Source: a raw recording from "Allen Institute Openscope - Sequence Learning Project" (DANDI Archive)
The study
Head-fixed mice on a running wheel passively watch three 2 s greyscale natural movie clips (A, B, C) while two-photon imaging records four visual cortical areas at two depths each. Random-order sessions come before and after training on the fixed sequence A-B-C. The collection was made to ask whether cortical neurons come to predict a learned sequence, and whether this is common to several areas.

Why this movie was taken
It is a random-order session with grey screens, after 3 recorded training sessions, 35 min in. Awake female mouse, 132 days, Cux2-CreERT2;Camk2a-tTA;Ai93: GCaMP6f in upper-layer excitatory neurons, brighter when a cell fires. Posteromedial visual cortex (PM), 161 µm deep, single plane. Left: fluorescence, fixed contrast. Right: dF/F against each pixel's median in this clip, 0 (black) to +44% (white); flickering speckle is noise. 142 frames over 59.32 s, about 0.42 s apart, each averaging 4 raw frames, so fast events are blurred; motion-corrected, smoothed; 1.2 µm pixels. Onsets (s): grey -1.3, C 0.7, B 2.7, A 4.8, A 6.8, C 8.8, grey 10.8, C 12.8, B 14.8, grey 16.8, grey 18.8, C 20.8, A 22.8, A 24.8, C 26.8, C 28.8, B 30.8, B 32.8, A 34.8, C 36.8, grey 38.8, C 40.8, grey 42.8, grey 44.8, C 46.8, C 48.8, grey 50.8, grey 52.8, C 54.8, A 56.8, B 58.8. Mean running speed: 0 until 51 s, then 2-3 cm/s.

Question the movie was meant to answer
Which cells, if any, change in brightness, when, and is there any relation to clip identity, grey screen or running?

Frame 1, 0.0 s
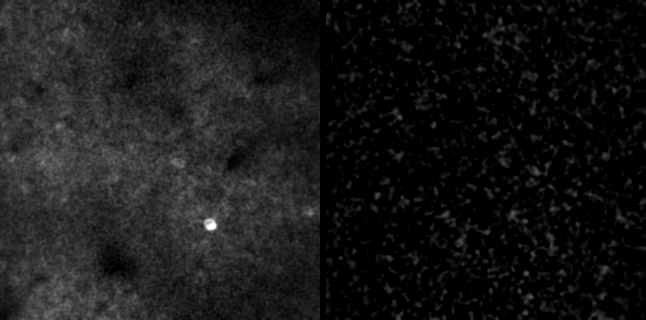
The tissue is layer 2/3 of PM, a higher visual area that receives input from V1 and other cortical and thalamic sources. Its excitatory neurons carry GCaMP6f: when a cell spikes, calcium enters through voltage-gated channels and binds the sensor, so fluorescence rises within tens to hundreds of milliseconds and decays over roughly a second or less. Because layer 2/3 pyramidal cells usually fire sparsely, each 2 s clip may recruit only a few, and frame averaging will blunt brief bursts. The random order lets responses to clip identity be separated from sequence position, and any effect of training would need comparison with the earlier session.

At this moment the mouse is still and has been viewing grey for 1.3 s, and the network appears quiet. The dF/F map holds only scattered speckle, with no soma-sized patch standing out. Most of the baseline glow is diffuse, probably neuropil (dendrites and axons), with a few faint ring-like somata whose nuclei exclude the sensor; the dark patches are probably blood vessels or their shadows. One soma is far brighter than the rest yet shows no matching dF/F rise, so it sits near its own median. High sensor expression or chronically raised calcium could explain it, and brightness alone does not show firing.

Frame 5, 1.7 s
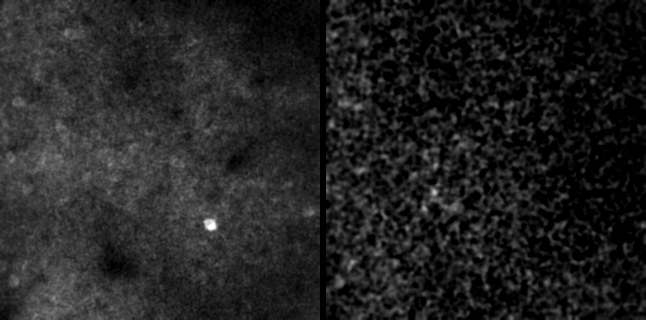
PM's neuropil becomes more active over the first second of clip C. Diffuse dF/F rises slightly by 0.8 s, just after the grey-to-C switch, then more clearly at 1.3 and 1.7 s, when raw fluorescence reaches about 3% above its median across much of the field, least along the side farthest from the brighter neuropil. A gradual build-up would suit visually driven input recruiting many labelled dendrites and axons, with GCaMP6f summing their small calcium signals. The mouse is not running, so locomotion cannot explain the rise, although arousal could.

Individual cells are less convincing. One soma in the field's corner, beside the brightest neuropil, stays raised by about 13% from 1.3 to 1.7 s and may be starting to fire; most other bright spots last a single frame. The field's fine structure stays steady, so a change of focus is not needed to explain the diffuse rise. One presentation cannot separate a C response from a general response to movie onset or a spontaneous fluctuation; later C and grey periods can test this.

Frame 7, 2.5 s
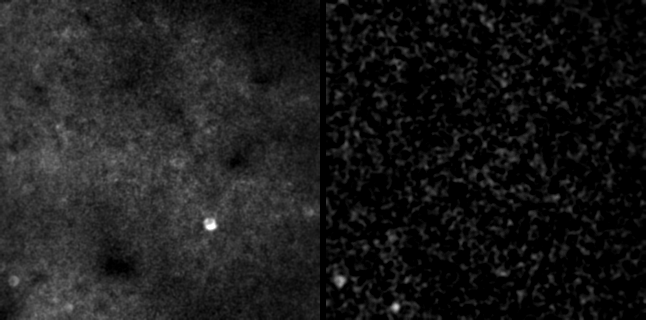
A layer 2/3 neuron near the field's corner, beside the brighter neuropil, fires a clear burst late in clip C. Its soma is only slightly raised at 1.3 and 1.7 s, exceeds the +44% ceiling at 2.1 s, and has partly faded by 2.5 s, when its ring shape is still visible in the fluorescence. This quick rise and slower fall fit several spikes followed by calcium clearance and GCaMP6f unbinding; the weak signal that first drew attention there was probably the start of this firing. A second small soma nearby brightens at 2.5 s, but needs another frame to confirm it. The two peak at different times, as expected if each cell prefers different moments of the clip, though spontaneous firing could look the same.

Meanwhile, the neuropil rise fades by 2.5 s although C is still playing, so it was transient rather than sustained throughout the clip. An onset response, specific clip content, or a brief change in arousal could each explain it.

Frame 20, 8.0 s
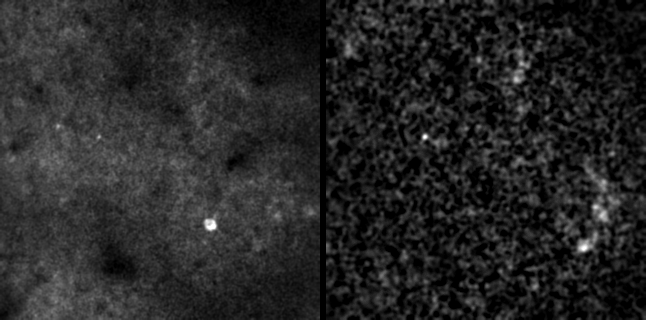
PM's layer 2/3 neurons fire in turn from the end of B through two As. A cell above the small vessel-like patch fires 1.9 s into B, at 4.6 s, and a weaker cell in the corner opposite the bright neuropil joins at 4.6-5.0 s. At 5.0 s, 0.2 s into A, a neuron in the upper field more than doubles its fluorescence after being weakly raised at 3.4 s. Its proximal dendrites light up too, as expected if back-propagating spikes open calcium channels along them. A lower-edge cell fires briefly 0.7 s into A.

By 6.3 s the switch neuron's burst has cleared, but at 6.7 s, late in A, it fires again more weakly, together with a vessel neuron about 15 µm from the late-B cell. In the first second of the repeated A the switch neuron adds nothing new, so it does not respond reliably to A's onset; sensitivity to the B-to-A change, adaptation or spontaneous firing remain possible.

At 8.0 s, 1.2 s into the repeated A, neuropil rises about 5% across the field, and a small soma with branched processes brightens on one side. The mouse is still, so visual drive or arousal could contribute.

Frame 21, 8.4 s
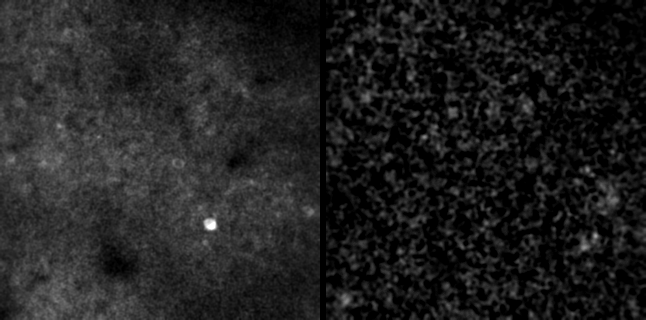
The neuropil activity that rose at 8.0 s is subsiding while the repeated clip A is still playing, so it was brief. The small soma and the branched processes beside it are much weaker by 8.4 s, with only a diffuse remnant. GCaMP6f can lose most of a small signal in 0.4 s, so a few spikes followed by calcium clearance could explain this. The connected, branching shape is what a soma and dendrites of one or two active neurons would give.

Tissue movement through the focal plane is a weaker explanation. The brightest soma and the faint ring-like cells keep the same fine structure, while the side cell, already raised at 7.6 s and strongest at 8.0 s, fades as calcium would. The cluster brightened 1.2 s into this A but was absent at the same moment of the previous A, so a response to A is possible but unproven. Neuropil still sits about 3% above its median, and no cell clearly starts firing here.

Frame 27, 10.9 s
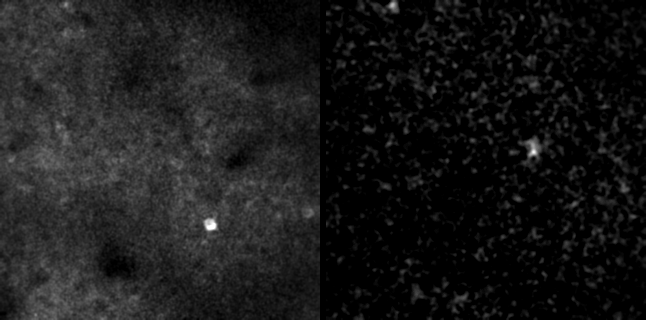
A layer 2/3 neuron beside the dark vessel-like patch builds up activity during clip C. Its soma appears at 9.3 s, about half a second into the clip, strengthens at 9.7 s and exceeds the dF/F ceiling at 10.1 s as a clear ring in the fluorescence. This staircase, from roughly 26% to 41% to 64%, suggests repeated spiking, with calcium entering faster than it is cleared. It falls to about a quarter of its peak by 10.5 s, before grey begins, as expected once spiking stops. A cell at the field's edge rises and falls alongside it, then partly returns at 10.9 s, which fits a second, smaller burst of its own.

The neuropil, meanwhile, dims through C. This weakens the idea that C itself drove the earlier field-wide rise; the grey-to-movie transition remains possible, since this C followed A.

At 10.9 s another patch appears near the vessel, diffuse and with short extensions, probably a soma or dendrites just out of focus. Grey began only about 0.1 s earlier, so firing late in C or spontaneously is as plausible as a response to grey.

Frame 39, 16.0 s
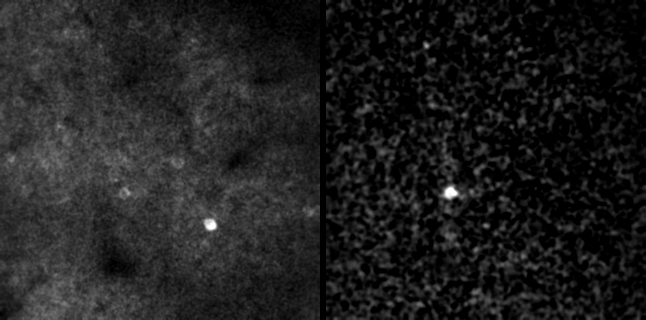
PM falls quiet during grey, then two layer 2/3 neurons fire at different times in the clips that follow. Neuropil drops about 4% below its median 0.6 s into grey, the patch near the vessel is gone by 11.8 s and no soma stays active, so a sustained grey response there is unlikely. Grey is not wholly silent: a cell near one edge flares for a single frame at 12.2 s, probably spontaneously.

About 0.7 s into C, the corner neuron beside bright neuropil exceeds the dF/F ceiling. It has dropped sharply by 14.3 s, yet is still raised at 15.1 s, just into B. That lingering signal outlasts a simple GCaMP6f decay, so further spikes probably topped up its calcium. Its position matches the corner soma of the first C, but it peaks earlier in the clip here, so any preference for C is not tied to one moment.

By 16.0 s, 1.2 s into B, a mid-field neuron absent at 15.1 s fires strongly, its ring now visible.

The neuropil rises only weakly and partly after grey-to-C, but more broadly during B. This weakens the grey-to-movie explanation; B input or arousal remain possible.

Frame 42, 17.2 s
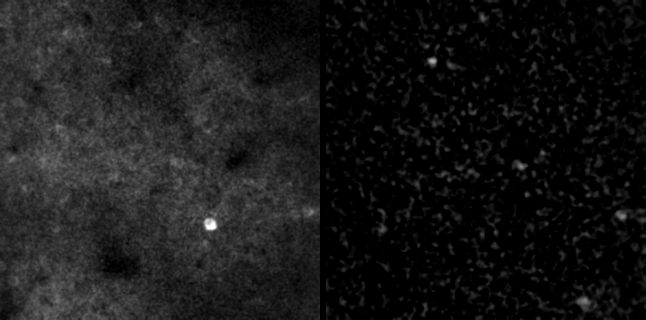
Several layer 2/3 neurons take turns firing late in B, and PM then quiets as grey begins. The mid-field neuron is still above the dF/F ceiling at 16.4 s but nearly gone by 16.8 s, while a cell above the vessel, its ring newly visible, rises at 16.4 s and stays raised at 16.8 s. At 16.8 s, two neurons on the side with bright neuropil and one in the opposite lower corner flare abruptly, each over a faint soma. Grey is only just starting, so their spikes belong to late B. The cell above the vessel and the lower-corner cell also fired as the first B ended, at 4.6-5.0 s, so a scene near the end of B may drive them. The mid-field neuron shows no such match, having stayed near baseline through that first B.

By 17.2 s the first two have almost vanished, the third keeps under half its signal, and neuropil dims broadly. Loss of visual drive plus calcium clearance fits these falls. Weak patches persist beside the vessel and near the upper field, so the silence is not complete.

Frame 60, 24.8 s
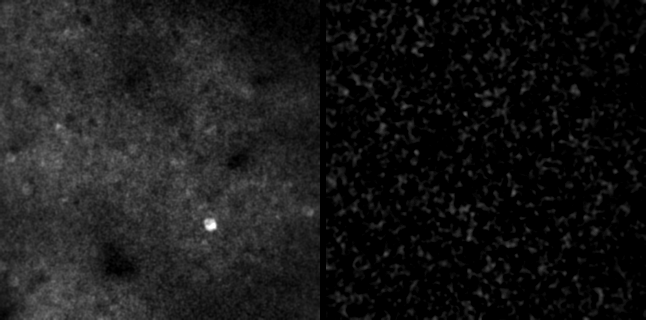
PM's layer 2/3 stays sparsely active through the two greys, and its diffuse activity then rises modestly around clip C. The weak patches left from B are gone by 18.5 s, as expected once firing stops and calcium is cleared. A cell cut off by the field's edge is bright at that moment, 1.7 s into grey, in both fluorescence and dF/F, so it probably fired without a movie, though movement at the edge could mimic this. It is gone by 19.8 s.

Neuropil is somewhat higher at 21.0 s, 0.2 s after C begins, and stays raised at 22.3 s. This partly revives the grey-to-movie explanation, but recovery from the 17.2 s dip had already begun during grey, so arousal could contribute.

Cell signals are weak: a diffuse patch beside the brightest soma late in C, and a small cell that stays 15-25% raised from 23.6 to 24.4 s in A. At 24.0 s, 1.2 s into A, the branched processes that lit up at the same moment of an earlier A faintly brighten again, making clip-driven input to that cell more likely. By 24.8 s, as A ends, neuropil is low and no soma stands out; the mouse remains still.

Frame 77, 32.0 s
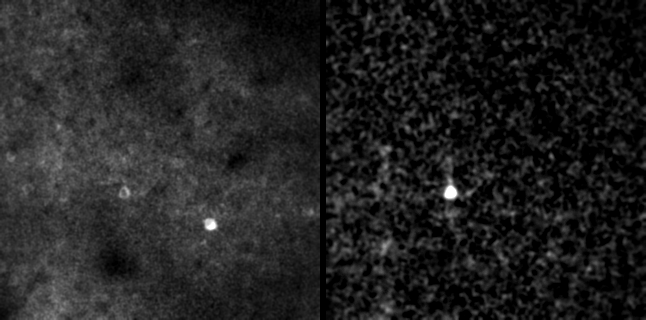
PM's layer 2/3 moves through a series of single-cell bursts across the repeated A, two Cs and into B. At 25.2 s, 0.4 s into A, the neuron that burst at the earlier B-to-A switch fires strongly, so it needs no preceding B. The branched processes brighten weakly at 26.1 s, 1.3 s into A, and the vessel neuron that fired late in an earlier A fires at 26.5 s, again late in A. Repeats at matching moments of A suggest clip-driven input.

The corner neuron is active 0.5 s into C, stays raised to that clip's end, peaks far above the ceiling at 29.0 s, 0.2 s into the second C, and fades during it. Signal lasting about 2 s needs repeated spikes. The same soma fired in two earlier Cs, so it is a candidate C-related cell. A weaker cell in the opposite corner follows a similar course. The vessel neuron fires again late in the first C, so it is not exclusive to A.

At 32.0 s, 1.2 s into B, the mid-field neuron fires strongly, its ring and proximal dendrites lit, probably by back-propagating spikes. It fired at the same moment of the previous B, again with broader neuropil activity; the immediate B repeat can test this.

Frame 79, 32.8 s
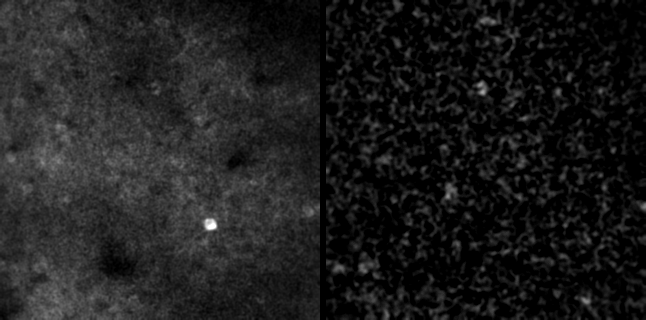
The mid-field neuron's burst ends as the first B finishes. Its soma is still above the dF/F ceiling at 32.4 s, but its dendrites have already dropped into the background. Thin dendrites, with more membrane per volume, generally clear calcium faster than a soma. By 32.8 s the soma keeps about a quarter of its signal and its ring is lost, a fall that calcium clearance and GCaMP6f unbinding can account for.

This course closely repeats the earlier B: strong 1.2 s and 1.6 s into the clip, nearly gone at 2.0 s. The soma lies in the same place, which strengthens the case for clip-locked input, though two trials remain few.

The cells that fired at the end of earlier Bs return weakly: the one above the vessel is slightly raised at 32.4 s, and at 32.8 s the lower-corner cell and one beside the bright neuropil are about 15% above baseline, exactly where they flared at 16.8 s. Their dimness could mean fewer spikes to the same scene. A faint soma in the upper field also becomes visible. The second B is only just starting, so it has not yet been tested.

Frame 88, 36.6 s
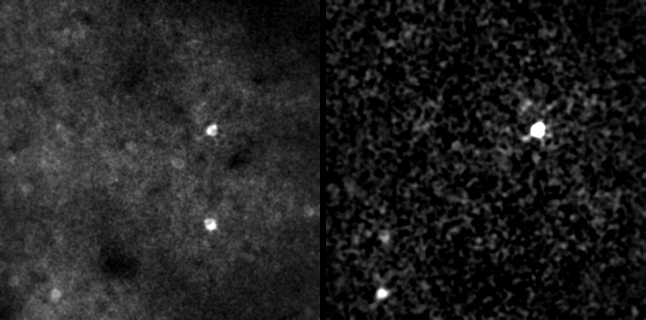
The mid-field layer 2/3 neuron passes the repeat-B test. It is silent 0.9 s into the second B, fires above the dF/F ceiling with its ring visible at 1.3 s, and leaves only a trace at 1.7 s. A third burst at nearly the same moment makes clip-locked input the best explanation, without needing a particular preceding clip. Neuropil is low at 33.7 s and recovers only modestly, so the cell's response does not depend on a broad rise.

The late-B group follows: the neuron above the vessel fires at 34.5 s, and at 34.9 s the lower-corner cell and two beside bright neuropil brighten together, as at 16.8 s. B thus recruits one cell and then a small group in order.

During A, the switch neuron is weakly active 0.1 s in, and the side soma fires from 34.9 s, with its branched processes lit by 35.8-36.2 s, as in three earlier As. At 36.6 s the vessel neuron bursts strongly with short dendrites lit, its third late-A burst.

A neuron on the bright-neuropil side fires too. It lies roughly 50 µm from the corner C cell, so it does not count against that cell's C selectivity.

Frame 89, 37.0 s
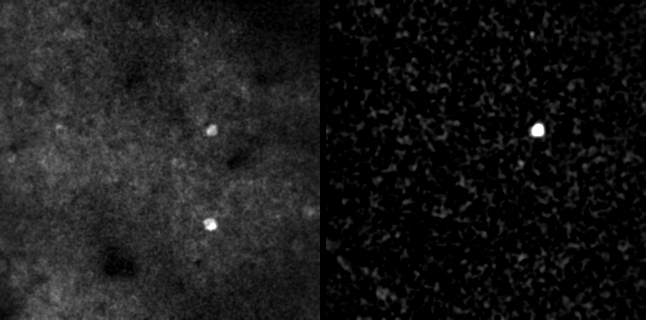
The late-A bursts are ending as clip C begins. The neuron near the vessel stays above the dF/F ceiling, but its soma is dimmer in the fluorescence, having lost about a third of its rise, so its calcium is already falling while the ceiling hides the decline. Its short dendrites have returned to background before the soma, the same order as in the mid-field B cell, which fits faster clearance from thin processes.

The neuron on the bright-neuropil side falls from a bright soma to a faint, diffuse remnant within one frame, keeping about a fifth of its signal, and the neuropil dims across the field. An end to spiking with calcium clearance and GCaMP6f unbinding is enough to explain both, since other brief bursts here fall about as fast.

C is only about 0.2 s old, so the dimming says little about C itself. The corner C candidate, a different cell farther into the corner, is silent so far. Its earlier activity about 0.5 s into C makes the next frames the fair test.

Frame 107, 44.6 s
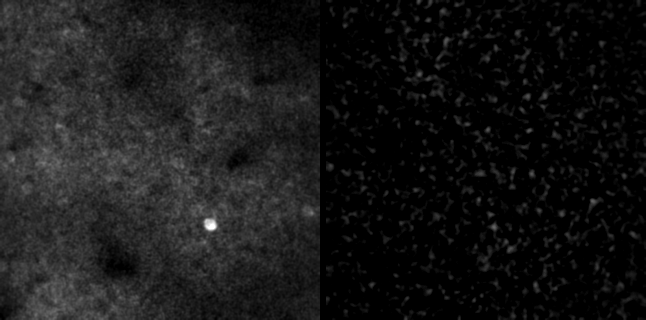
The brightest layer 2/3 neuron proves to be excitable: it fires a strong burst in grey. At 39.5 s, 0.7 s after C ends, its soma exceeds the dF/F ceiling and dendrites light up in several directions, probably through back-propagating spikes. Only a weak somatic trace remains by 40.8 s. Its high baseline therefore has not saturated GCaMP6f, and high expression remains plausible. Earlier greys showed no such burst and it is absent at 43.3 s, 0.5 s into the next grey, so spontaneous firing is likelier than a reliable response to grey. A second cell, in the upper field near the vessel, fires briefly at 40.0 s, also in grey.

Before that, the vessel neuron fades during C, a cell beside the large dark area fires 0.6 s into C, and a short streak near the vessel is active from 38.3 to 39.1 s. Neuropil is low at 39.5 s but already higher at 40.8 s, just as C starts, too early to credit to C. It then subsides in grey, where PM is quiet by 44.6 s.

The corner C candidate stays silent through both Cs; the patch seen 0.9-1.3 s into the second lies about 50-60 µm away. Its preference for C is therefore unreliable from trial to trial.

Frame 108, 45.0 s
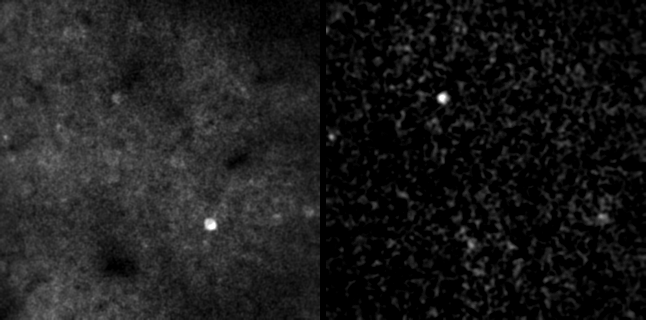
A layer 2/3 neuron in the upper field fires abruptly in grey, more than 2 s after the last movie ended. Its soma is indistinguishable at 44.6 s, then at 45.0 s reaches about the dF/F ceiling and stands out in the fluorescence. A one-frame rise like this fits a brief burst of spikes filling the soma with calcium. One grey had simply followed another 0.2 s earlier, so there was probably no visual change to drive it. With the mouse still, spontaneous or internally generated recurrent activity is the likelier source, although a single event cannot exclude delayed or expectation-related input.

The neuropil rises only slightly, by about 2%, so this is not yet a broad network event. Weak patches at one edge, toward the opposite side and below the brightest soma may be other cells firing weakly, but they are dim and single-frame. The field's fine structure stays the same, which favours weak activity or noise over a change of focus.

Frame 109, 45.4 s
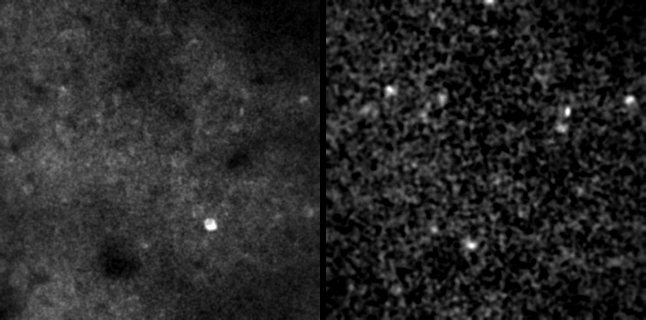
PM's activity becomes broader in grey as the upper-field neuron's burst ends. That cell drops from about the dF/F ceiling to half its signal in one frame, which fits a few spikes followed by calcium clearance. Meanwhile, several small soma-sized patches appear together, in the upper field, at its edges and as a close pair, some over newly visible bright points, and the neuropil rises diffusely to about 5% above its median, matching the largest earlier rise, at 8.0 s in A. The patch between the large dark area and the brightest soma strengthens over two frames, making it the best case for real firing.

No movie has played for about 2.6 s and the mouse is still, so a spontaneous network fluctuation or arousal could recruit these cells together. Fine structure across the field is as steady as in quiet frames, so a focus shift is unlikely to have produced it. The neuropil rise shows that grey alone can accompany field-wide brightening, further weakening clip onset as its general cause.

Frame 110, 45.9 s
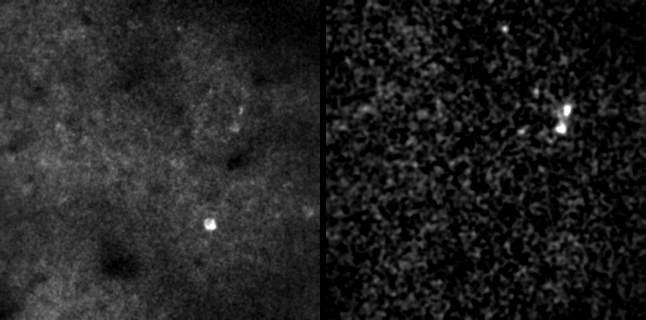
Activity in PM's layer 2/3 narrows toward one small site while the broader grey-period event subsides. The close pair of patches above the small vessel-like dark area was already raised at 45.4 s, and now both members exceed the dF/F ceiling and stand out in the fluorescence. A rise over two frames fits continued spiking with calcium accumulating. They may be two neighbouring cells sharing recurrent input, or one cell's soma and a thick dendrite; the elongated upper patch and faint signal between them leave both open. The upper one sits where a streak was active by itself around 38.3 s, while the lower patch stayed near baseline, which favours separate structures.

Nearly all the other patches from 45.4 s vanish. The neuropil falls but is still about 3% above its median, so the pair does not simply follow the field-wide signal. The patch beside the brightest soma is gone too, so the pair now replaces it as the best case for real firing.

The screen has been grey for about 3 s and the mouse is still, so spontaneous local activity is likeliest.

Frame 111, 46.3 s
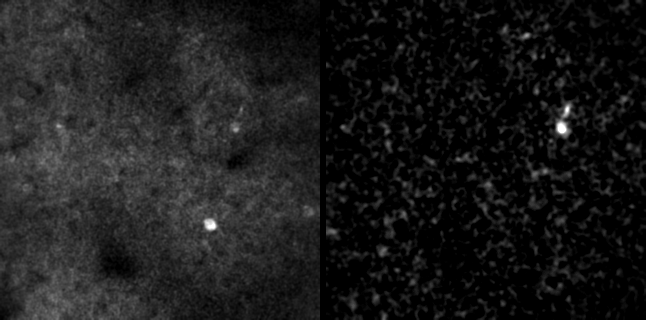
The close pair remains active as its two members diverge. The lower one has become a compact, round patch still above the dF/F ceiling and is still brightening in the fluorescence, while the upper one has thinned to a weaker streak at about half its earlier signal. A soma that keeps spiking while its proximal dendrite clears calcium could look like this, as in the mid-field B cell and the vessel neuron. Two separate cells are at least as plausible: the streak was active from 38.3 to 39.1 s while the lower patch stayed near baseline. The lower patch is about 9 µm across, smaller than the roughly 12 µm of other active somata here, so it may be a soma cut off-centre or a thick process. It has brightened over three frames, so its cell probably fired repeatedly.

Around it, the neuropil dims further, most clearly across the upper field, and no other soma joins in. C is still about 0.5 s away and the mouse is still, so this local activity is probably spontaneous; one event cannot test anticipation.

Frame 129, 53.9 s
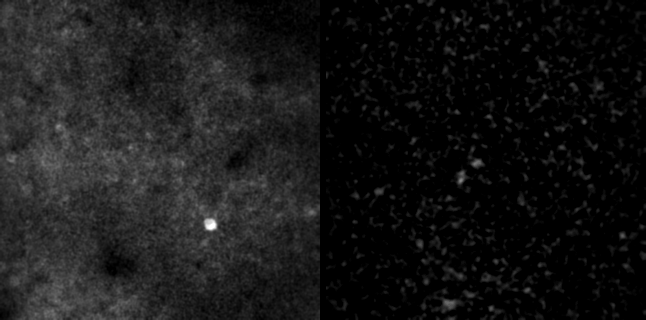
PM's corner neuron, beside the bright neuropil, now gives its strongest support for C-related firing. Its soma is moderately raised 0.7-1.6 s into C, gone as C repeats, then far above the dF/F ceiling 1.3 s into the repeat. It stays there 0.5 s into grey, probably through late spikes plus slow calcium clearance, and is gone by 52.6 s. Timing and strength vary, so this may be a looser preference than the mid-field B cell's.

The cell above the vessel-like area follows no clip: its compact patch peaks at 47.5 s in C, stays bright through both Cs, weakens in grey and is nearly gone by 53.9 s. About 7 s of signal needs repeated spiking, or unusually slow clearance. The streak beside it comes and goes separately, bright at 47.1 s but absent at 48.8 s, which keeps open that they are two cells.

After running begins near 51 s, a neighbour of that cell and weak mid-field patches appear, but neuropil falls to about 3% below its median. Slow running in grey therefore brings no evident general activation.

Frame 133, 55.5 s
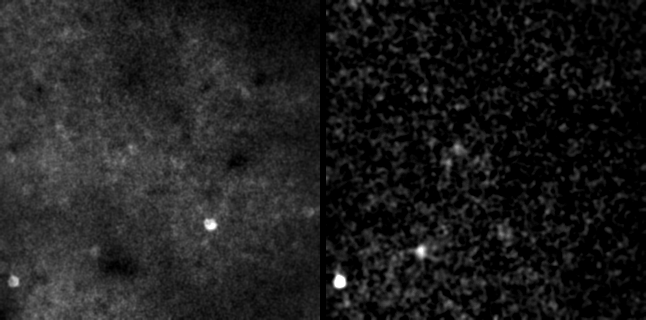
PM's corner neuron beside the bright neuropil fires strongly as C returns, adding to the case for C-related firing. Its soma is undetectable at 54.7 s, just before C, then exceeds the dF/F ceiling 0.3 s into the clip and stays there at 0.7 s, its body distinct in the fluorescence. Probable repeated spikes keep calcium high, though the ceiling hides its course. Such an early start was seen before only when one C followed another, at 29.0 s; here it comes after grey. The same soma stayed near baseline in the Cs at 8.8, 20.8, 36.8 and 40.8 s, so its preference remains variable.

The neuropil is low in grey and rises broadly by 55.1 s, staying raised at 55.5 s. Running had already started without such a rise, so it is not sufficient alone; the grey-to-C input regains support, perhaps enhanced by arousal.

By 55.5 s a neuron above the large dark vessel-like area also fires, with a faint process beside its soma. The mid-field pair from 53.9 s was gone within a frame; the diffuse patches now nearby are offset, so they may be other cells.

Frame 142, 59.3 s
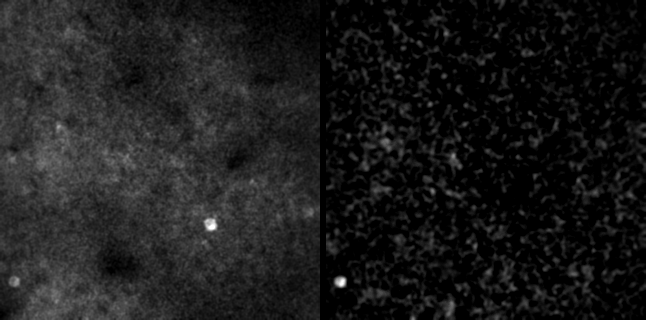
PM's corner neuron gives its strongest response through late C, then shows that it is not active for C alone. Its soma becomes larger in dF/F and much brighter in fluorescence by 56.4 s, as expected if repeated spikes add calcium. It fades during A, leaving only a weak trace at 58.1 s, but is raised again at 58.9 s. B is then only 0.1 s old, so the new spikes probably came late in A.

A recruits two familiar neurons in order. The switch neuron fires 0.4 s in, at 57.2 s, as near the start of three earlier As. The vessel neuron, active late in C at 56.4 s, fires again at 58.9 s, probably late in A as three times before. Two lower-edge cells fire around the C-to-A switch. Neuropil falls while slow running continues; in PM, faster running often goes with lower activity during visual stimuli [PMC8967903], so running need not raise it.

By 59.3 s only the corner cell stands out. The movie ends 0.5 s into B, before the mid-field cell's usual 1.2 s response. That cell and the late-B group are the cleanest clip-linked candidates; the A cells and the variable corner cell follow, and learned prediction remains untested here.

